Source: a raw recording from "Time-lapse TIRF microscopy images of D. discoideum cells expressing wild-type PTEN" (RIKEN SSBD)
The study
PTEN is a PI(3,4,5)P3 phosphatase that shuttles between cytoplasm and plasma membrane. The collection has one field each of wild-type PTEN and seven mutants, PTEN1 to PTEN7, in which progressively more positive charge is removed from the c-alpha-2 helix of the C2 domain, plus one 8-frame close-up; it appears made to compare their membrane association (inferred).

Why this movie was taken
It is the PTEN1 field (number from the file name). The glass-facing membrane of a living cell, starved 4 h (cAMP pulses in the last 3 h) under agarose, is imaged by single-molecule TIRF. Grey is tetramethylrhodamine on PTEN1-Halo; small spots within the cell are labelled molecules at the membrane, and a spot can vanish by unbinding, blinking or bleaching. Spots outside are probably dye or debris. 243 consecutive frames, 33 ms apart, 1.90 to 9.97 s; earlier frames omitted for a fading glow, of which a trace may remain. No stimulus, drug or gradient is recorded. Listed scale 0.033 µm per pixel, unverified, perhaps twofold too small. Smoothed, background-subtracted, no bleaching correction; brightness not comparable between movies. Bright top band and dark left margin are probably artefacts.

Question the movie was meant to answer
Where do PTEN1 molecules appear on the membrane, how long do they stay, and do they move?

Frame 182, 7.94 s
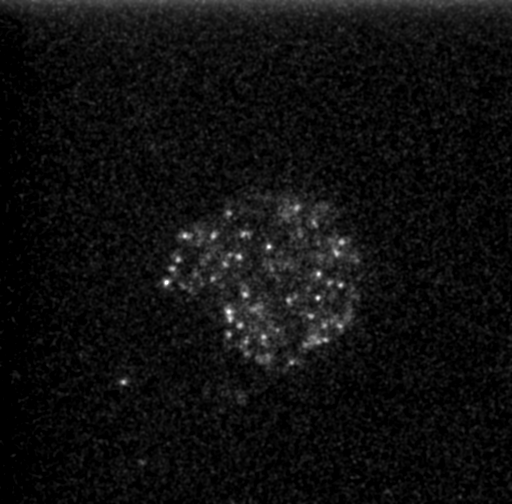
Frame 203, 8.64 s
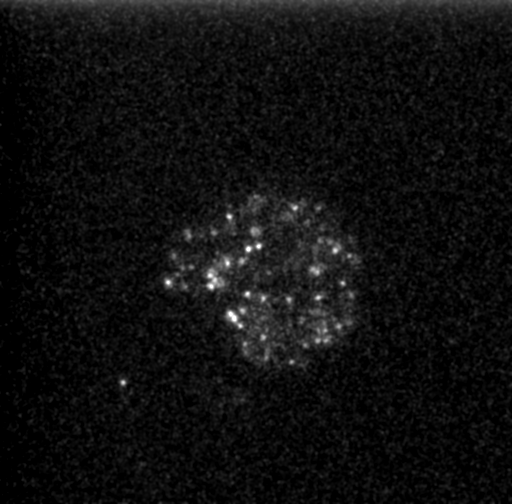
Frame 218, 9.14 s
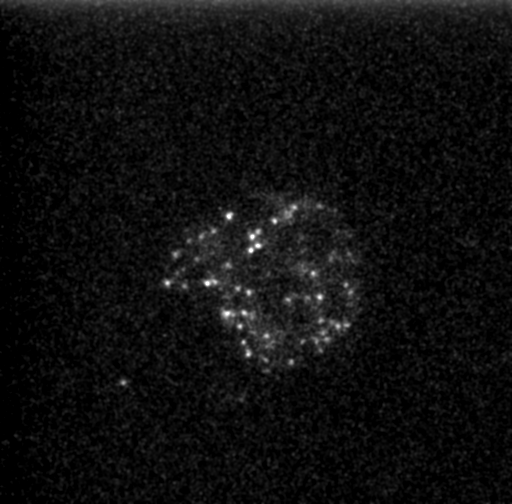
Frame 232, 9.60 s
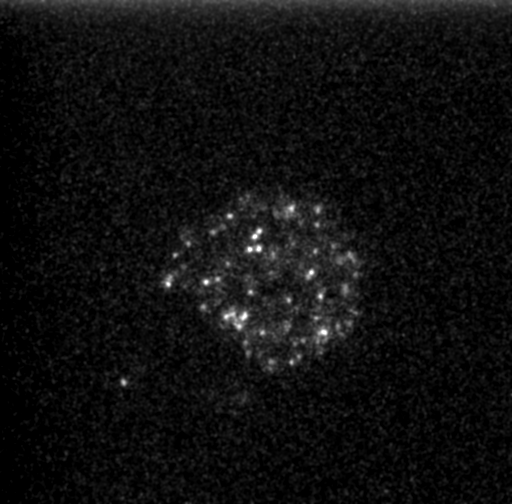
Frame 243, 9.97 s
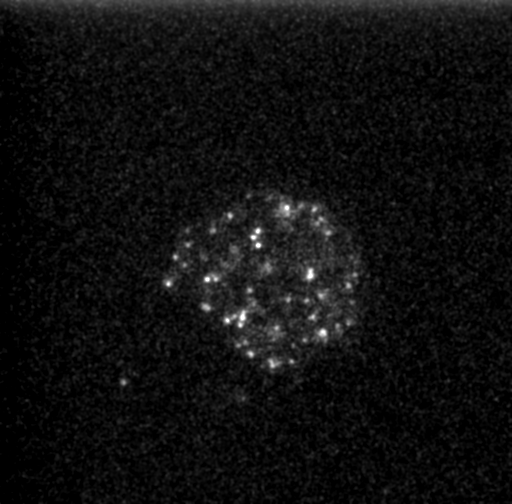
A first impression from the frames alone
A compact quartet of slow PTEN1 molecules builds around the longest-lived one. Seen: the old molecule is joined by one at 8.24 s, then by two more by 8.90 s. All four stay within a few spot widths to at least 9.60 s, and three remain at 9.97 s. The top two keep nearly the same spacing and orientation from 9.14 to 9.97 s. Most tracked arrivals in this movie last about 0.2 s, so several stays near or above 1 s gathered in one small place look unusual. Inference: a lipid nanodomain, a cortical corral or cooperative docking could lengthen stays locally. Earlier visitors beside the same molecule near 7.07 s were brief, so any such state may switch on late.

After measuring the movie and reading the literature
Four lingering PTEN molecules meet, probably by chance
Four single PTEN1 molecules really did sit close together on one cell's underside for over a second, but that cell carries so many long-staying molecules that randomly placed ones form groups like this about as often.

PTEN shuttles onto the inner face of the plasma membrane, and each bright spot here is one labelled molecule while it stays bound. The first reader saw three newcomers settle beside the longest-lived molecule and asked whether that patch of membrane holds PTEN longer.

What was seen: one event in one cell, and it is real. Crops show four separate spots. The old molecule is followed through all 243 frames without a gap; newcomers arrive at frames 191, 203 and 209, and all four coexist for 34 frames, about 1.1 s. Equal brightness fits single molecules, with no drift or duplicated frame. The group is loose, about 21 px across.

Evidence against my reading comes first. I pooled the reader's proposed test over PTEN1, WT and PTEN2. Arrivals near a resident molecule lasted a second or more in 41 cases against 32.2 expected (p = 0.009; 0.036 when shuffled within local blocks). The effect is fragile: at the two stricter thresholds PTEN1 shows none (p = 0.51 and 0.72, power for a doubling 0.80) and the pool becomes 0.083 and 0.164. With re-found tracks removed, the default PTEN1 test had power of only 0.51. Mis-linked dim tracks or uneven membrane could cause the lean. Group counts also sit slightly above random means in 5 of 6 comparisons, none beyond the 95% range.

Still, this quartet needs no special patch. Stays have a heavy tail, so long stayers accumulate: 58% of spots on view belong to tracks of 34 frames or more, and about 43 are present at once. The source paper already fits PTEN1 stays with three rates, the slowest 0.5 per second, and its curve predicts an even heavier tail than mine. Random placement of the observed long tracks gives 8.5 groups of four per movie, against 10 observed. The build-up around an old molecule happened for 1 of 27 long-lived molecules, and at least once in 42% of 300 random placements, though that count cannot detect clustering (power 0.03). Close pairs show no excess (1.04, P = 0.30), though mild clustering would be missed.

The four do not move as one body; only the top pair does, and it was chosen for looking fixed. A long arrival at frame 108 argues against a late switch. PTEN5 and PTEN6 could not be tested.

Positive feedback between PTEN and PI(4,5)P2 with possible lipid clustering has been proposed (PMC7048775). I conclude, at about 80%, that this is a chance meeting of stably bound molecules. Cause and mechanism are untested; a weak local effect remains possible and needs many cells.

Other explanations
1. Local patch or cooperative docking that lengthens stays (about 12%). Test: stay length of arrivals 6-18 px from a resident molecule against 18 px or more. For: PTEN1 without exclusions 0.102 vs 0.060, p = 0.03. With re-found tracks removed, near arrivals are ahead in 3 of 3 movies, singly p = 0.086, 0.226, 0.062 for reaching 34 frames; WT mean stay p = 0.043. Pooled: p = 0.009 (34 frames), 0.027 (mean stay). Stricter thresholds: pooled with PTEN1 at 30, p = 0.022 and 0.011; PTEN2 at 1.5 times, mean stay p = 0.022. Against: PTEN1, the movie in question, loses it at thresholds 35 and 40 (p 0.51 and 0.72, power for doubling 0.80) and the pool goes to 0.083 and 0.164; PTEN1 block-wise p = 0.14 before exclusions and 0.10 after; pooled block-wise mean stay p = 0.086; PTEN2 at 1.2 times p = 0.53. Many settings were tried, with no correction. Re-found or mis-linked dim tracks, and uneven membrane, could give the same lean.
2. Cortical corral or shared support moving the group (about 4%). Against: in 5 of 6 pairs lag-5 step correlation is -0.34 to 0.03. For: the top pair is 0.64; 1 of 61 close windows and 0.1% of distant ones reach 0.6. That pair was picked because it looked fixed.
3. Artefact: drift, duplicated frames, particle splitting, tracker swap (about 3%). Against: checks.
4. A state that switches on late (about 1%). Against: the long arrival at frame 108.

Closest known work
PMC4161299 (opened, in part; source): same protein, dwell states and hopping clouds. Differs: no local grouping of stays found in the parts read.
PMC3542079 (opened, keyword passages): PTEN(G129E) has three binding states with different mobility and lifetime, the stable one suppressed at the front. Same: explains long stays. Differs: cell-scale polarity.
PMC7048775 (opened, keyword passages): PI(4,5)P2 density stabilises PTEN binding; suggests PTEN-induced PI(4,5)P2 clustering and positive feedback. Nearest to the reader's idea. Differs: kinetics on artificial bilayers and mutants in cells; clustering is suggested, not shown as grouped stays.
PMC6203803 (abstract opening only): PIP3 suppresses stable PTEN binding; cell-scale.
Left as new: only the unproven lean towards longer stays near resident molecules; the long stays are not new.

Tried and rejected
Rigid-shift random placement without exclusion gave more groups by chance than observed (12.2 vs 10 at 28 px, 5.0 vs 3 at 22 px) because it allows overlaps, so it was repeated with a 3.5 px exclusion, which gives a lower chance level (8.5 and 1.95). Dwell versus distance was repeated over tracker settings, exclusion rules, movies and blocks. My earlier statement that WT and PTEN2 were not significant was incomplete: WT mean stay had p = 0.041, and the pool is significant at the default setting. The power of 0.95 was for the default PTEN1 set without exclusions; with them it is 0.51. Arrivals 0-6 px from a resident (27% long) were left out because tracker confusion is likely there. Co-movement of all four was not found. The planted-cluster control for the strict build-up count failed (power 0.03), so that count shows only that chance suffices. 3 of 27 long-lived molecules gain three or more long arrivals within 22 frames (random mean 2.0), two of the three in the lower right.

